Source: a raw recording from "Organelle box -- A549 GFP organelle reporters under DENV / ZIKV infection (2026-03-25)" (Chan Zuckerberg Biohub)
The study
Live A549 human lung adenocarcinoma cells, each well carrying one GFP-tagged organelle marker, were imaged in 3D every 6 h on a spinning-disk confocal under four conditions: two uninfected replicate wells, Dengue virus and Zika virus. The collection allows organelle and cell appearance to be compared over time with and without virus.

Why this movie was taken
It is one field of an uninfected control well (A4), a reference for the infected wells with the same marker; nobody chose it for what it shows. Left: GFP-tagged SLC3A2, a plasma membrane marker, as the archive's maximum projection, which may not span the whole cell depth; gamma 0.7, fixed contrast, brightest parts can saturate. Right: label-free phase of the same field, one plane, reconstructed from brightfield. There are only 4 frames, at 0, 6, 12 and 18 h after the first frame; filming began a few hours after virus was added to the infected wells. Scale 0.353 µm per pixel. Cells can move, divide or detach unseen between frames. No bleaching, drift or focus correction was added. There is no nuclear or viral channel, and fields of one well may overlap.

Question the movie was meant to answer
Without virus, do cell number, cell shape, cell arrangement and the SLC3A2 signal change over 18 h, and if so how?

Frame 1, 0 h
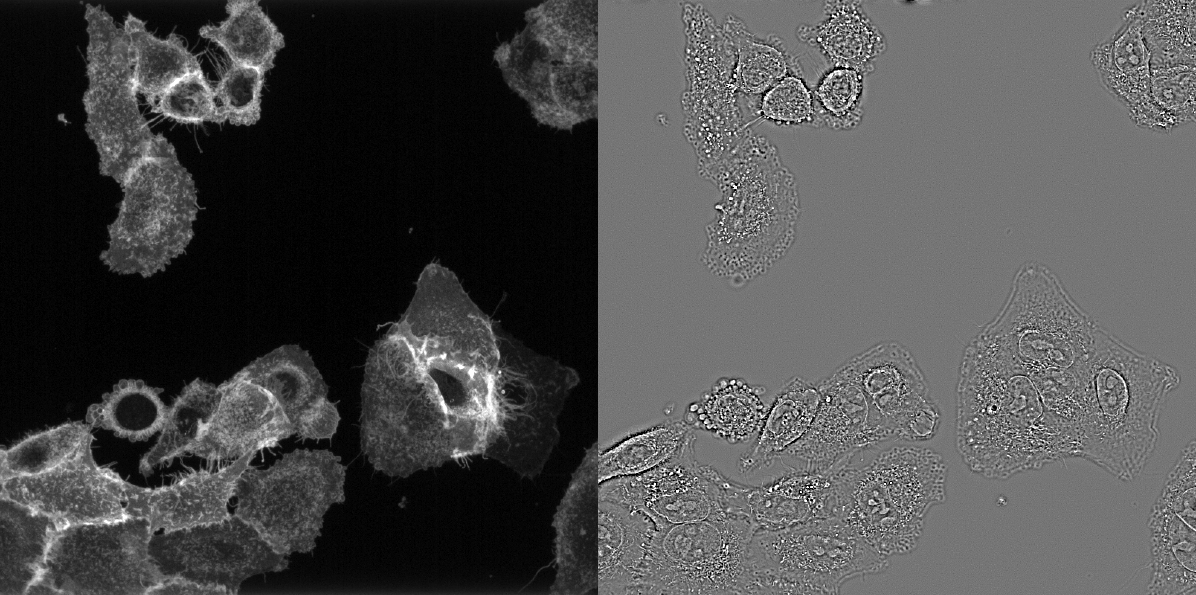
These are A549 cells, an epithelial line from a lung adenocarcinoma, which spread on the substrate, crawl, divide and hold together in loose islands. GFP tags SLC3A2 (CD98 heavy chain), a single-pass glycoprotein that, in other work, escorts amino acid transporters such as LAT1 to the plasma membrane and binds β integrins, linking nutrient uptake to adhesion and growth (PMC10562705). Here it outlines the cell surface, and this uninfected well tests how much number, shape, arrangement and signal change without virus.

At the start the culture is sparse: roughly twenty-five cells, some cut by the field edge, cover about 40% of the substrate in separate islands, with much bare surface to grow or migrate into. Most are well spread, and phase shows intact nuclei with nucleoli. SLC3A2 covers their surfaces in a fine mottled pattern, probably small folds, microvilli and some internal vesicles, and marks thin protrusions or retraction fibres at the edges. It is brightest where neighbours meet, as expected where two membranes adjoin or overlap, so brightness there need not mean more protein per membrane. Expression also seems to differ between cells.

One rounded cell beside the lower island is ringed by membrane blebs. It could be dying, dividing or poorly attached; its dark centre probably reflects a projection that misses its top and bottom membranes.

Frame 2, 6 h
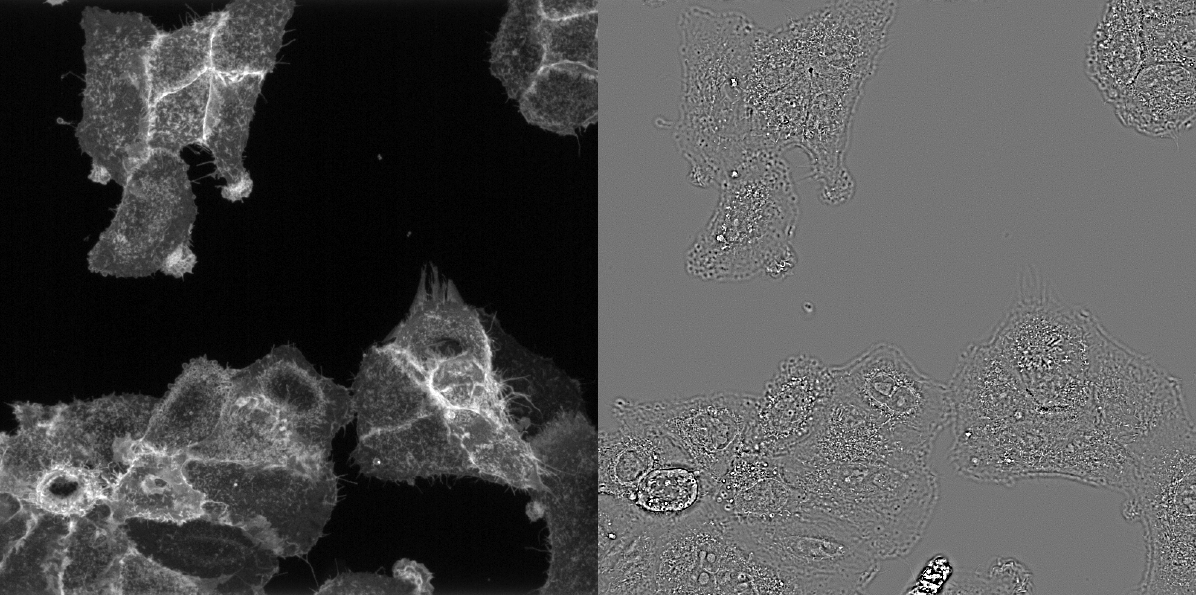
The cells spent these six hours spreading and joining up, and one has now entered mitosis. At the tip of the right cluster, the cell that had a nucleus with nucleoli at 0 h has lost its visible nuclear outline. In its place phase shows a ring of short, radially arranged rods about 15 µm across, which fits condensed chromosomes in prometaphase. Its leading margin has drawn back, leaving SLC3A2-marked fibres over its old footprint. In other cells, focal adhesions come apart at mitotic entry and the withdrawing margin leaves such retraction fibres (PMC9106588), so this is probably mitotic withdrawal, still far from full rounding.

In the upper island, four compact cells flattened into a sheet, while the island still appears to contain six cells, so its larger area needs no division to explain it. SLC3A2 now marks nearly straight borders between them, probably where membranes are pressed together by adhesion under cortical tension. In the lower island, cells closed the gap and reached the neighbouring cluster. Ruffled, SLC3A2-rich knobs at several free edges probably reflect folded membrane.

Two attached cells, one with a finely blebbed edge, now lie about where the blebbing cell and its elongated neighbour were. It may therefore have survived and re-spread, though detachment is not excluded. Another cell in this island is rounded, high in phase contrast and fringed by fibres. No chromosome array can be made out in it, so mitosis, poor attachment and early death all remain possible.

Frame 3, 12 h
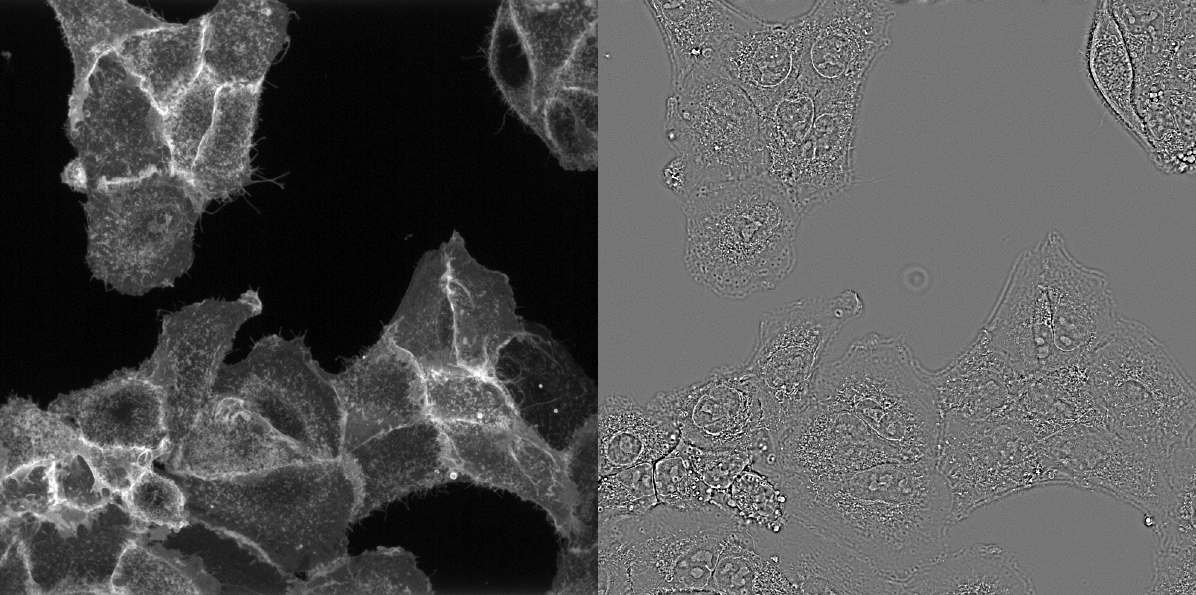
The cells are still joining up, and the cell that was in mitosis has now divided. At the right cluster's tip, two flat cells of similar size and SLC3A2 signal lie either side of a new straight border, each with a nucleus and nucleoli close to it. They occupy the place where one cell held condensed chromosomes at 6 h, and their front has advanced again over the ground it gave up. In other cells, daughters re-spread along retraction fibres into the mother's footprint (PMC7614879); the fibres seen at 6 h may have served that way here, although the re-spreading itself fell between frames.

The two lower islands have fused, and SLC3A2 now marks a continuous border across their former gap, as expected when membranes press together. From the lower island one cell has extended roughly 20 µm over bare substrate toward the upper island, carrying an SLC3A2-rich ruffled tip that fits active protrusion. In the upper island, the lowest cell has broadened and formed a straight border with its neighbour, and another cell has joined at the field edge. Two of that island's edge knobs have gone, so these folds are temporary.

The rounded cell is no longer recognisable. Several small, compact cells with bright borders occupy its area, compatible with daughters re-spreading, although six hours hides the sequence. The high-contrast body seen at the lower edge at 6 h has gone; it carried no clear SLC3A2 signal, so it was perhaps debris or a dead cell. Surface labelling persists and shows no clear general loss.

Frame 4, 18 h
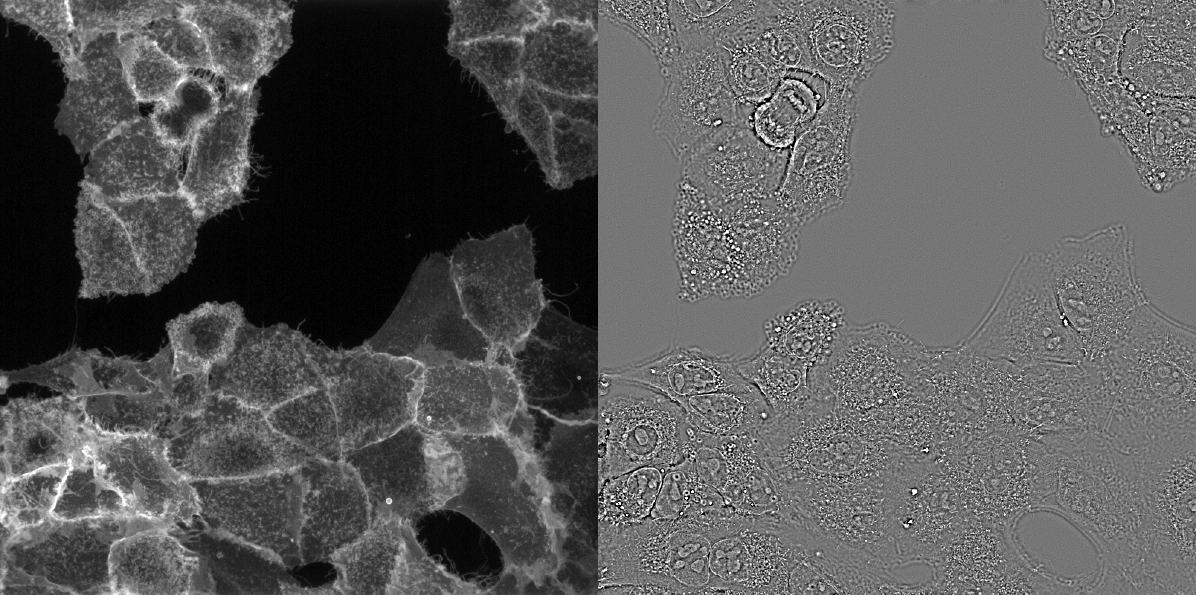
The uninfected cells are both multiplying and closing into a sheet. In the upper island, one cell has rounded into a pinched, peanut-like outline, with thin SLC3A2-marked fibres still tethering it to its neighbours. Phase shows two band-like masses inside, about 11 µm apart, which fit separated chromosome sets in late anaphase as the cortex constricts between them. Beside it, two small cells, each with a nucleus, lie where one cell was. That island's lowest cell now has a border down its middle, and so does a broad cell in the lower island. These fit completed divisions, though unseen rearrangement remains possible.

Spreading cells have filled most of the bay at the lower edge, leaving two small gaps, the larger about 32 by 17 µm. The protrusion toward the upper island did not bridge: a compact, strongly labelled cell covered in small blebs is now there, with a second nucleus just behind it. The protruding cell may have withdrawn, divided, or both.

Over 18 h, cell number and contacts rose, partly through entry at field edges, and the area covered by cells grew from about 40% to two thirds of the field. SLC3A2 stayed at the surface, and its average signal per covered area was almost unchanged, so more total label in the field mainly reflects more covered area. Infected wells should therefore be judged against a growing, joining culture.

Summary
A549 cells are epithelial: they crawl and spread where substrate is bare, adhere where they meet, and divide. Elsewhere, SLC3A2 is known to support amino acid transport and integrin signalling (PMC10562705); here its GFP tag shows the cell surface, not those activities.

At 0 h the cells lay in separate islands, some compact and others well spread. By 6 h the upper island's compact cells had flattened into a sheet with nearly straight SLC3A2-marked borders, which probably reflect adhesion under cortical tension. By 12 h the two lower islands had fused. A protrusion seen at 12 h was gone at 18 h.

Division is well supported at two sites. At the right cluster's tip, a nucleated cell at 0 h held a ring of condensed chromosomes at 6 h, with its margin drawn back along fibres, and two nucleated cells lay there at 12 h. In the upper island, a pinched, rounded cell at 18 h held two separated chromosome masses. Other new borders at 18 h fit further divisions. By then the lower cells formed a nearly continuous sheet with two small gaps.

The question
The movie answers this partly. Cell number rose, by eye from about 25 at 0 h to roughly 40–45 at 18 h; division contributed, but its share cannot be separated from entry at field edges. Shape and arrangement clearly changed: compact cells flattened (0 to 6 h), islands fused (6 to 12 h), and the lower sheet nearly closed (18 h). Cell cover rose steadily, about 39, 47, 58 and 67% of the field, although bare substrate remained above the lower sheet. SLC3A2 stayed at the surface in all four frames and increasingly outlined shared borders. Its mean signal per covered area rose by less than 10%, so no general loss occurred. Three other uninfected fields, two of them in the second well, likewise gained cover with little change in mean signal. Small expression changes remain unresolved, because overlap, folding, possible saturation and incomplete projection all affect brightness. No infected cells are shown.

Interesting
1. The mitotic cell at 18 h keeps SLC3A2-marked fibres to its neighbours across narrow gaps, and the one at 6 h left fibres on bare substrate. In other cells retraction fibres preserve a memory of the mother's shape and guide re-spreading (PMC7614879); whether fibres to neighbours do so is a guess. I am confident of the fibres, not of their role. Imaging every few minutes with histone and E-cadherin markers, then cutting fibres by laser, would test this.

2. The two probable sisters at the right cluster's tip are equally labelled at 12 h. By 18 h each had spread from roughly 500 to 750 µm² in outline, and its signal per area had fallen by about a quarter to a third, while the total per cell barely changed. Spreading may therefore thin a fixed pool of surface SLC3A2. Confidence is moderate, from one pair outlined by hand. Cell tracking with a general membrane dye and full-depth SLC3A2 totals would test it.

3. The lower bay has a concave margin fringed with short spikes at 12 h, and is an oval gap at 18 h, smooth along one side and lined with curled fibres along the other. In other epithelia, actomyosin cables are strongest where the tissue edge is concave, alongside crawling (PMC4510701); the same mix might help close this gap. The shape is clear, the mechanism a guess. Actin and myosin imaging, with myosin or Rac inhibition, would test it.

